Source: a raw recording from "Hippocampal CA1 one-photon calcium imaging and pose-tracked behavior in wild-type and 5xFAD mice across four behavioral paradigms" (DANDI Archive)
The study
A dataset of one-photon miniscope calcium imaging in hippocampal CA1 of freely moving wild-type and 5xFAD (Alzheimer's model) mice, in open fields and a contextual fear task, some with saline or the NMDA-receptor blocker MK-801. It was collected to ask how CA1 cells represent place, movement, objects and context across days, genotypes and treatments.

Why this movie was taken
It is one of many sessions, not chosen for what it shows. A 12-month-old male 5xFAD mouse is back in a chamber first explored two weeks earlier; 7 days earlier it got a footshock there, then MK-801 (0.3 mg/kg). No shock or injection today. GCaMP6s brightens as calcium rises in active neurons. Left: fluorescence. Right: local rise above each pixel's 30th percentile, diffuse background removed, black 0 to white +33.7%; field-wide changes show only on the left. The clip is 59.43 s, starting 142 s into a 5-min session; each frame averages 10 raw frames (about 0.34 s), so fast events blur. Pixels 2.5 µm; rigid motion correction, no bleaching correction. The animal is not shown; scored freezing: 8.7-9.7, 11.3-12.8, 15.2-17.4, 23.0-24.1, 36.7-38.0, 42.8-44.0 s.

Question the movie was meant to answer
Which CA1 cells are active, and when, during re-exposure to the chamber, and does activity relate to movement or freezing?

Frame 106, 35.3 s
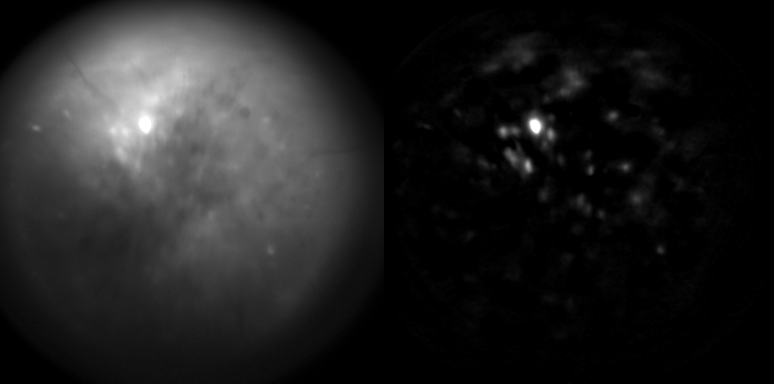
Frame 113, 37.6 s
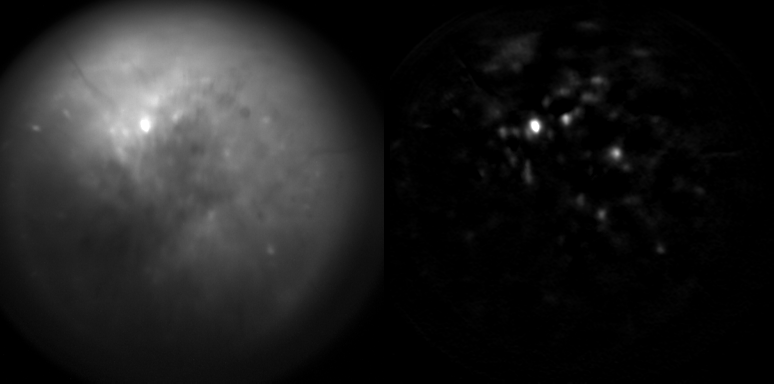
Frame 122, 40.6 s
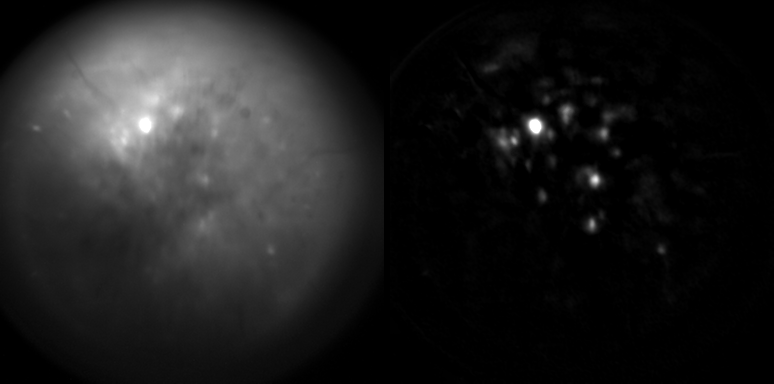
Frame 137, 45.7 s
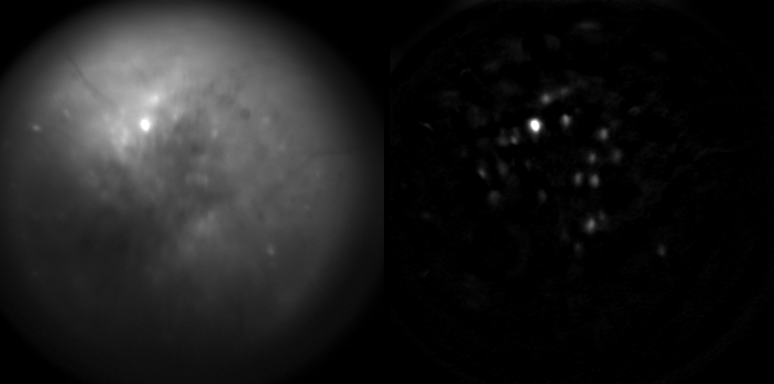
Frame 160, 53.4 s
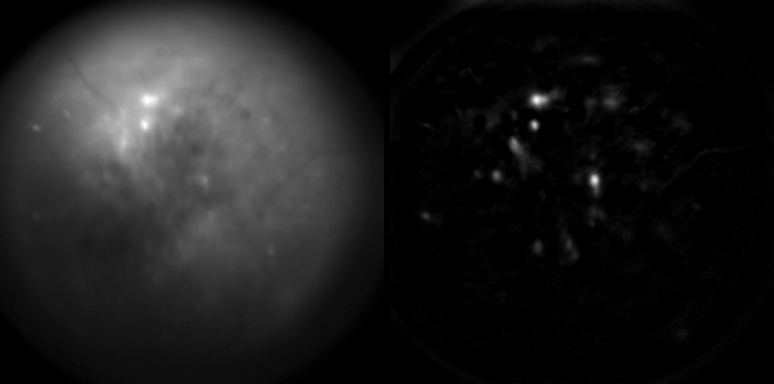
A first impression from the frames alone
One CA1 cell fires two stacked, exceptionally large bursts and stays elevated for over 20 s. Seen: the soma rises from 34.2 s, dominates raw fluorescence by 35.3 s and shrinks. It expands again from 38.3 s to slightly more than before, then declines from about 42 s. Other bright cells in the clip rise once and fade. Inference: two prolonged complex bursts, perhaps plateau-driven or tied to re-entering a place field. The regrowth and an ordinary later decay argue against failed calcium clearance. Hyperactivity in the 5xFAD background is possible, but one cell cannot show it.

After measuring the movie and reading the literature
One bright cell's two overlapping calcium surges
One hippocampal cell in one freely moving mouse brightened twice within five seconds, the second surge starting before the first had faded, and took about 20 seconds to dim; this most resembles ordinary piling-up of calcium signals in an unusually active cell, but the firing behind it was not measured.

The tests that would settle this could not be run: there was no unclipped, unbinned or full-session trace, no position, voltage or cell marker. My first stacked-event criterion also missed the target itself and was replaced. What follows concerns one cell in one clip.

A CA1 neuron reports firing through GCaMP6s, which rises quickly and falls over seconds. If the cell fires again before the first signal fades, the second rise sits on the first.

The double rise is real. At 34.2 s a soma on the border of the dark central area began to brighten, and within 1.4 s it dominated the picture. The display clips its core, so I used flank pixels that never clip. They rise to 24 units at 35.6 s, fall to 13 at 37.9 s and rise to 29 at 39.6 s, with noise of 1.4. The surrounding annulus and the whole field do not follow. Averaging ten raw frames could merge brief bursts, but could not create a two-second fall and regrowth.

Both rises come from nearly one place. Footprints correlate at 0.97, or 0.91 for the second increment alone, against 0.19-0.59 for three neighbouring events. Sources displaced 1.5 px or more never matched in simulation, but the simulation cannot judge smaller shifts. Two cells stacked in depth remain possible.

The claimed contrast with other cells fails. Only 13 of 43 sources rise once; 8 of 43 make stacked pairs, this one included, as do sources in all five other movies. Among the 15 brightest, such pairs appear in three of five, and not in the wild-type saline mouse. Nothing follows about genotype.

What is unusual is degree. The cell is largest by 1.2-fold, in an estimate that favours it, with the largest integral. Its decay, 5.7 s, is slower than 67 of 69 others in the clip, and its rises are slow. Residual firing, slow clearance or another cell type could each cause that; deconvolution depends on the assumed decay.

Behaviour explains little: the motion correlation vanishes without one two-second bin, and a rise follows two of six freeze ends. Plateau potentials, place-field re-entry and 5xFAD hyperactivity are untested.

The record does not mention such an event, and I found no paper on the dataset. The nearest paper opened, a CA1 miniscope study, fits and subtracts overlapping events as routine; two-photon work describes large, prolonged CA1 transients. Only this instance is new.

I conclude, at about 75%, that one very active cell summed two bursts of activity. The mechanism is not shown.

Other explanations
1. Two cells, each bursting once (about 10%). Against: footprint r 0.91-0.97 and 0 simulated matches at 1.5 px or more. Not excluded: cells stacked in depth within 1.5 px; sector B/A ratios range 0.89-1.40 and the A-fall increment matches A poorly (r 0.58).
2. Motion, focus, bleaching, display, averaging (about 2%). Unclipped pixels show the dip; annulus and field do not follow; registration shift at most 1.9 px (record).
3. One event with failed clearance (about 3%). The partial fall and second rise argue against it. Slowed clearance added to summation is not excluded, given the slow decay.
4. Interneuron or astrocyte (about 10%). CAG is not cell-type specific (record; inference); slow rises and a large round footprint fit; no marker.
5. Plateau-driven bursts or place-field re-entry: a mechanism within the leading explanation, about 25%, untested.
6. Movement or freezing. Input-motion r 0.26 (3 of 29 shifts as large), -0.12 without one bin; freezing p 0.33; a rise follows 2 of 6 freeze ends. Not supported, but one clip has little power.
7. 5xFAD hyperactivity: one cell cannot test it. Bright stacked sources are 0 of 15 in the wild-type saline movie, but also 0 of 15 in 5xFAD F19 and 4 of 15 in wild-type F31; no genotype claim.

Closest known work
NEAREST: PMC8775446 (opened in part). CA1 miniscope imaging of freely exploring mice with GCaMP6s-like sensors. Same: overlapping events in one cell are expected; a fitted event is subtracted so subsequent peaks can be scored (Fig. 2D caption). Differs: no single 20-s double event, no 5xFAD, no fear context. Left as new: only this instance, at the upper end in size and decay.

PMC12483510 (opened in part). Two-photon CA1 GCaMP6s, head-fixed. Same: large, often prolonged somatic transients discussed as complex spike bursts; large 'solitary' transients often form no place field (Fig. 5 caption). Differs: position known; not stacked events.

PMC13247236 (opened in part). CA1 'plateau-like' large calcium events. Differs: odour task, head-fixed, jGCaMP8f, 10-SD definition.

PMC12405281 (opened in part). One-photon CA1 imaging in 5xFAD during fear conditioning. Differs: network measures, not event shape, in the passages read.

PMC9744181 (opened in part). Open-field CA1 microendoscopy; cells accepted for fast rises and exponential decays. Differs: no 5xFAD, no stacked event.

PMC8204558 (abstract only). CA1 hyperactivity in 5xFAD slices.

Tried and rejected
- Stacked-event criterion at 25% prominence: missed the target, so its counts are replaced by a check at 20% and 15%.
- Comparing the target's flank decay with other cells' DoG decays: different methods; replaced by the same flank method for all.
- Simulated displaced sources with an assumed footprint: too optimistic; redone with real noise fields, which is uninformative below 1.5 px.
- Raw mean over a 4-px disc: about 5 px off-centre and flattened by clipping.
- Free Gaussian fits to the A-fall and B-rise increments did not converge sensibly.
- Rank-1 SVD of flank pixels (97.6%): includes shared background, not decisive.
- Tau of 10-14 s from changing-pixel fits: affected by clipping and by a neighbour at y100, x146 that switches on at 49 s.
- Motion and freezing coupling: not supported.
- Same cell in the open field: fields register (r 0.58 global, 0.76 local), but the spot is off by about 4 px and shifts between events.
- Genotype comparison: too few movies; not attempted.

